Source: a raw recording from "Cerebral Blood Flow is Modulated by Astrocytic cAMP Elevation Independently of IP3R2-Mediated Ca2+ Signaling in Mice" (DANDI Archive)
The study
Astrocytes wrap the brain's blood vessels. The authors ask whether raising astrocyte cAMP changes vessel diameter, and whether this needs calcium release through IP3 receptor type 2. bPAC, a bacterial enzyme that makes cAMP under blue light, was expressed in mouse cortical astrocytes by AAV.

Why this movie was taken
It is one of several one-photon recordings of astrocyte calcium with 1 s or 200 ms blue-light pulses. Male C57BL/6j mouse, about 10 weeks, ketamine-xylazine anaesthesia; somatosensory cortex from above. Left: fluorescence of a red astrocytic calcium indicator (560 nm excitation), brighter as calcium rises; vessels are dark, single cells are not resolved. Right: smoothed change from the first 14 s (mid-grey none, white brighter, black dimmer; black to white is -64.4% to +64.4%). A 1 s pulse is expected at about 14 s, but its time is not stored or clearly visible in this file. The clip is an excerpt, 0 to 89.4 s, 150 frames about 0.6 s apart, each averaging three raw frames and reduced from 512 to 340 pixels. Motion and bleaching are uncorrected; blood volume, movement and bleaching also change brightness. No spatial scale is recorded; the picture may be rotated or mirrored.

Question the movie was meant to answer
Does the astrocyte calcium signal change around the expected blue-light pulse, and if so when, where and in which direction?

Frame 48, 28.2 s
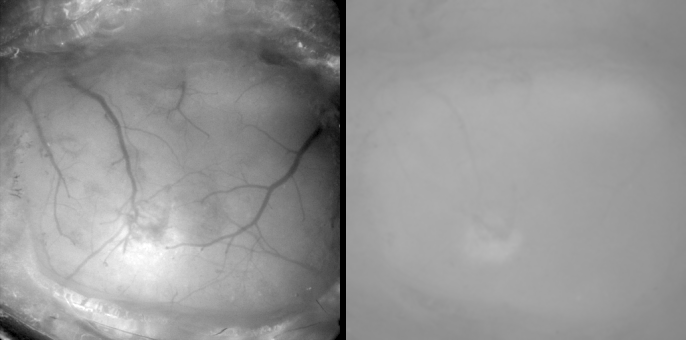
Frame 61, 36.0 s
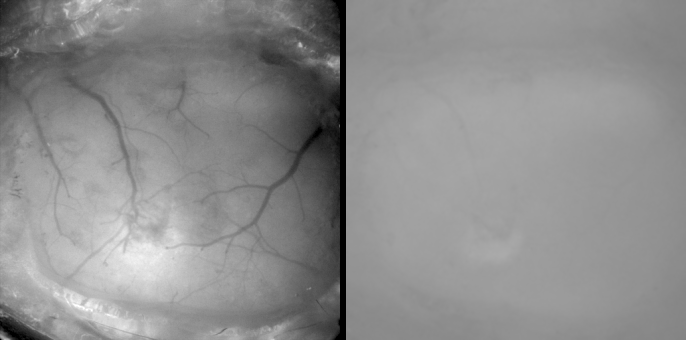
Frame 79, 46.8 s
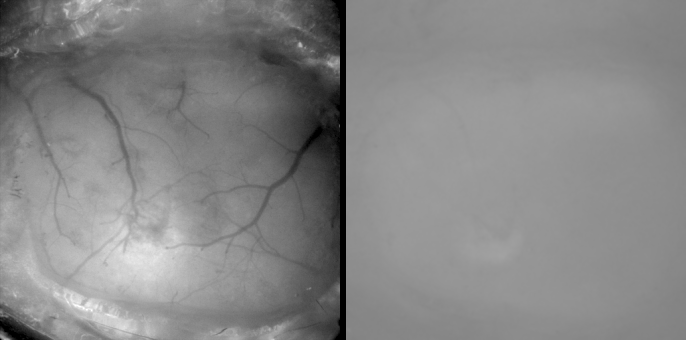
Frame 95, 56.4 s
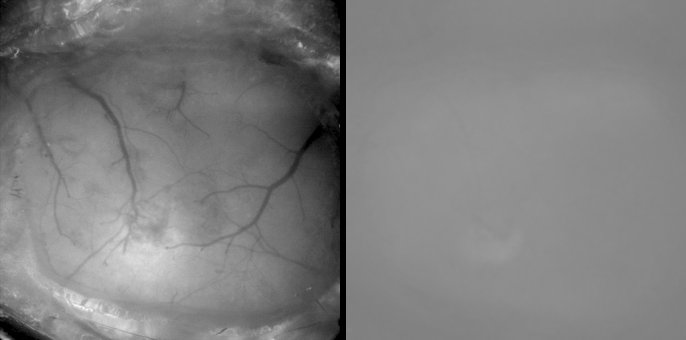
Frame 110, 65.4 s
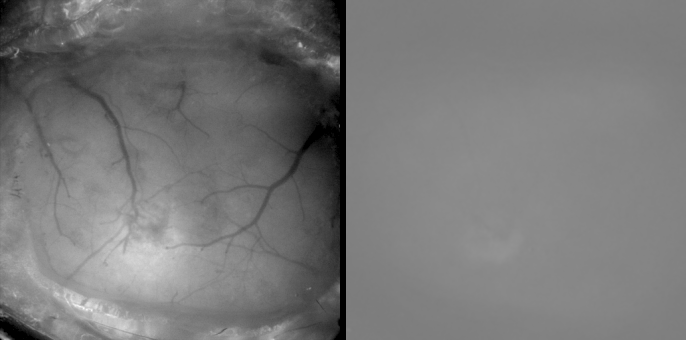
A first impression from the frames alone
The slow decline is nearly straight for about a minute and passes through baseline without levelling off. Seen: beside the central vessel the signal goes from about +22% at 28.2 s to +18% (36.0 s), +13% (46.8 s), +9% (56.4 s), +4-5% (65.4 s), about zero (72.6 s) and -7% (89.4 s). That is roughly 0.4-0.6 percentage points per second, with no inflection at baseline. Established: pump-driven recovery towards a resting calcium level normally slows as it approaches rest. Inference: the slow tail and the final dip may be one process, rather than a calcium tail followed by a separate undershoot. Candidates are a slow change in tissue blood absorbing 560 nm light, a resting calcium set point moving downward as cAMP acts, or indicator loss started by the pulse. Steady bleaching alone fits poorly because the 13 s before the pulse stayed flat to within 1%. If this is right, the late residue should not be read directly as lasting calcium release.

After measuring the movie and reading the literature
Astrocyte glow slides straight past its starting level
After a one-second blue-light pulse the astrocyte calcium signal in this mouse jumps, then falls almost straight through its starting level for about a minute; two recordings with a shorter pulse do flatten, about 6% below the start, but slow drift and changing blood volume could account for some or all of the part below the start.

First, what is missing: no bPAC-free, pulse-free, calcium-insensitive or reflectance movie was available, and nothing after 89.4 s. The cause of the late signal is therefore untested.

The described decline is real. The cortical signal falls from +19% at 28 s to +0.9% at 72.6 s and -5.8% at 89.4 s; a line fits within 0.39 points, and there is no stop at baseline. It is an average: the left cortex and upper rim slow within the clip, the middle and right do not.

How far it really goes below baseline is uncertain. The movies were drifting down before the pulse. Removing that drift as a straight line leaves the main movie at -2.7% or -0.7% according to the window, and two of the five other movies, both 1 s, then end above baseline. The first reader's remark that bleaching fits poorly holds for the descent, which is 6-10 times steeper than the drift, but not for the dip.

The sister movies show that the straight shape is not general. Both 200 ms movies, from two mice, flatten at about -6% uncorrected. In the same mouse, with the same peak and 28 s level, the short-pulse trace crosses zero 21 s earlier; both mice with both pulse lengths cross later after 1 s. These are single trials with unequal peaks in the other pairs, so pulse length is a lead. That the main movie would also flatten is inference: its own fit prefers no floor at all.

Is it one process? Possible, not shown. Tissue and vessel lumen fall in proportion, but scattered light makes that expected under most explanations. Blood absorption stays open: most fitted large vessels hardly change width, two narrow, and capillaries cannot be seen. Widefield occlusion is established, and blue light alone dilates arterioles, with a reported endfoot signal of -4%, the nearest printed result that I opened. Light-triggered indicator loss fits poorly, since longer pulses do not end deeper.

Averaging and excerpting matter: regional averaging straightens the curve, the excerpt hides the ending, and absent bleaching correction could produce the dip. The source paper was not in the open collection and the record is silent.

The next step is cheap: the raw file has 1600 frames and this clip stops at 704. The remaining three minutes would show whether the trace flattens, recovers or keeps falling, and the first 255 frames would fix the drift.

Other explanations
1. More light-absorbing blood (about 30% as main cause of the sub-baseline part). For: 560 nm is absorbed by haemoglobin; widefield occlusion is established (PMC12119086); blue light alone dilates arterioles in naive mice, with endfoot GCaMP -4+/-1% (PMC5290324). Weakly against: large-vessel widths change about 1% or less by the end in most well-fitted segments, but main vein3 drifts to -2.6% and p2 of rec_16130125 to -4.9%; an imposed 3% stretch is recovered as 1.9-2.9%. Vessel contrast ends below its start in most segments, by 4-7% in the 200 ms movies, but between +0.9 and -6.5% in the 1 s movies and +1.1% in one thin branch. The near-constant lumen/tissue ratio (about 0.9) does not separate the rivals: lumen pixels carry mostly scattered tissue light, so diffuse capillary filling would give it too.
2. Bleaching or lamp drift (about 30% as main cause of the sub-baseline part; not of the whole descent). For: all six movies drift down over the first 10 s, and removing that as a line takes the dip to near zero or above in 3 of 4 1 s movies. Against: main late slope is 6-10 times the drift, and the uncorrected 200 ms traces stop falling, although a slow recovery could cancel drift there.
3. Indicator loss or dark state set off by blue light (about 7%). Against: 1 s should lose more, yet ends are -3.3% (1 s) vs -6.0% (200 ms) in mouse B and -5.4 and -2.4% vs -6.4% in mouse A; not decisive, as 1 s traces may be unfinished.
4. Motion, saturation, display: sideways motion excluded; panels agree in the tail. Focus change was not tested. Rim and bone follow at reduced size (glare, scatter or labelled tissue).
5. A response not needing bPAC: not testable here.

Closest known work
Nearest: PMC5290324 (passages read): blue light alone dilates arterioles in naive mice; astrocyte endfoot GCaMP6f -4+/-1% during light trains, treated as no calcium rise. Same: blue light, small negative astrocyte signal. Differs: no bPAC, two-photon, no minute-long tail or plateau in passages read. Left as new: only the time course after bPAC activation, cause unknown.
PMC6981284 (passages read): noradrenergic fibre stimulation; astrocyte calcium peaks at about 11 s and returns to basal by 70 s while cAMP stays raised. Differs: noradrenaline drive; return to, not below, basal in passages read.
PMC12119086 (passages read): blood occlusion signals in GFP mice; the main confound.
PMC10487464 (passages read): thinned-skull macroscope, blue LED, astrocyte Opto-alpha1AR; Gq, not cAMP; no sub-baseline calcium in passages read.
PMC13355343 (abstract only): calcium-cAMP crosstalk in olfactory bulb astrocytes.

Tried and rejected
Motion, tail saturation and display smoothing rejected. Drift as cause of the whole descent rejected; drift as cause of the dip not rejected. My first version said the clip ends before a floor near -6%; the floor profile does not support that number for the main movie. It also used the lumen/tissue ratio and the single spatial mode (98.6-99.7% of centred tail variance) as support; both are expected under most rivals and are withdrawn as evidence. A steepest-decline map mostly returned the edge of the search window, so no travelling front is claimed. Thin branches were too noisy or partly saturated. The 70-75 s main lumen/tissue ratio divides by near zero. One script failed and was rerun.

